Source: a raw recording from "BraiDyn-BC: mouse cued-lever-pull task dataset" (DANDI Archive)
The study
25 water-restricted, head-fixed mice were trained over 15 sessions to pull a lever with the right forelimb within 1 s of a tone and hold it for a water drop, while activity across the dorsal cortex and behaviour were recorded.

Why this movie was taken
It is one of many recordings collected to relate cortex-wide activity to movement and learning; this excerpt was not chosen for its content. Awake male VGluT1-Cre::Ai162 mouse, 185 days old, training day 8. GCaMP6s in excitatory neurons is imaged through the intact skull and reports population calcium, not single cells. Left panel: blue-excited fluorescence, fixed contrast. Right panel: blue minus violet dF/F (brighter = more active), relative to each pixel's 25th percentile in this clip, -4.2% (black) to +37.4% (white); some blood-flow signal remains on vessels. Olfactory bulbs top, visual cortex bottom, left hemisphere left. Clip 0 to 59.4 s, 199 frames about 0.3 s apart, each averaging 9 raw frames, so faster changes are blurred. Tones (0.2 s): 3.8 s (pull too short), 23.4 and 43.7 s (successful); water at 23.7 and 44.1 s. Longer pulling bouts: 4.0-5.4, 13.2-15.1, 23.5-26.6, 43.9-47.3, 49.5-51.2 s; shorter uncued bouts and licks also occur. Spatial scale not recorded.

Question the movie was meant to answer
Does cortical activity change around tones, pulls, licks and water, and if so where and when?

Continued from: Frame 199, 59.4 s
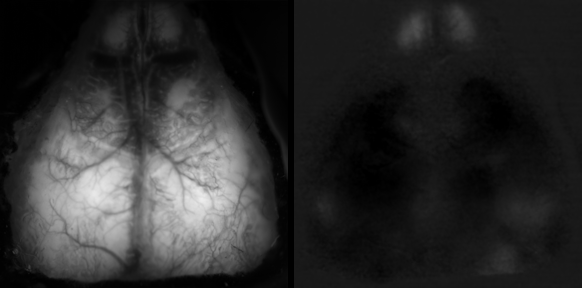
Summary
Excitatory neurons in connected motor, sensory and visual areas share cortical, thalamic and arousal-related drive, so activity in this awake mouse is organised into regional states, most of them tied to movement. GCaMP6s reports these as population calcium, slower than spiking. Every recorded pull, long or short, cued or not, is followed within about a second by a rise across both hemispheres, and nearly all come with licks. One state raises frontal motor areas and lateral, probably face or whisker, cortex while central somatosensory-parietal cortex stays lower (10.2, 18.6, 21.9, 57.9 s). Activity often passes to paired central areas and then the olfactory bulbs, and falls below baseline. In both rewarded pulls, frontal and central areas stayed active together while licking continued (23.9-26.7, 44.2-47.5 s). Brief bursts, strongest in probable visual cortex, opened several pulls (4.5, 13.5, 18.9, 23.7, 31.5, 37.5, 55.8 s). Residual blood signal may exaggerate some falls and dips.

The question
For movement, yes. Broad activity rises at pull onset far more than at randomly shifted times (about 9% against at most 4%), as expected from the movement-related activity seen across dorsal cortex in other work (PMC8324299). Central areas dominate late in the pulls at 5.1, 15.0 and 51.0 s, probably limb and postural feedback. Frontal activity follows licking: it persists through the long lick bouts after water, and at 50.4-51.0 s it collapses when licks stop although the lever is still held. Pulls and licks mostly coincide, so this separation is tentative, and water cannot be separated from the licking it triggers. No response can be assigned to the tone: pulls follow it within 0.2 s, cued pulls look like uncued ones, and frontal cortex was already rising a second before the 43.7 s tone. A clear left bias for the right forelimb is rarely seen. Aligning many trials to tone, pull, lick and water times, including missed trials, could isolate each.

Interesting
First, posterior bursts cluster at movement onset: nine of eleven large posterior peaks come within about 0.6 s of a pull starting, right-biased at 13.5, 18.9, 31.5 and 37.5 s, left-biased at 0.3 s and nearly symmetric at 4.5, 23.7 and 55.8 s. Two (33.0, 51.6 s) follow release. They could reflect eye movement or arousal. Interictal-like discharge is less likely, since such events in other GCaMP6 lines are usually symmetric and small or absent in visual cortex (PMC5604087). I am confident of the timing, but not of the cause; pupil and eye video with local field recordings would test it.

Second, central activity trails frontal activity by about 0.3 s, after short pulls as well as long ones (18.9-19.8, 31.8-33.6, 57.9-58.5 s). It may be movement drive followed by feedback. Yet a strong frontal-lateral event at 21.9 s has no recorded pull or lick, so unregistered whisking, preparation or internal state can also produce it. Body and face video with regression could decide.

Third, the bulbs follow rather than oppose cortex: they peak roughly 0.3-0.6 s after central and 0.6-0.9 s after frontal areas (33.6, 41.1, 59.1 s), and so look bright as frontal cortex falls. Sniffing after movement is a guess. I am fairly confident of the lag and not of sniffing, since blood or brain movement could contribute. Respiration recording and a calcium-insensitive fluorophore control would help.

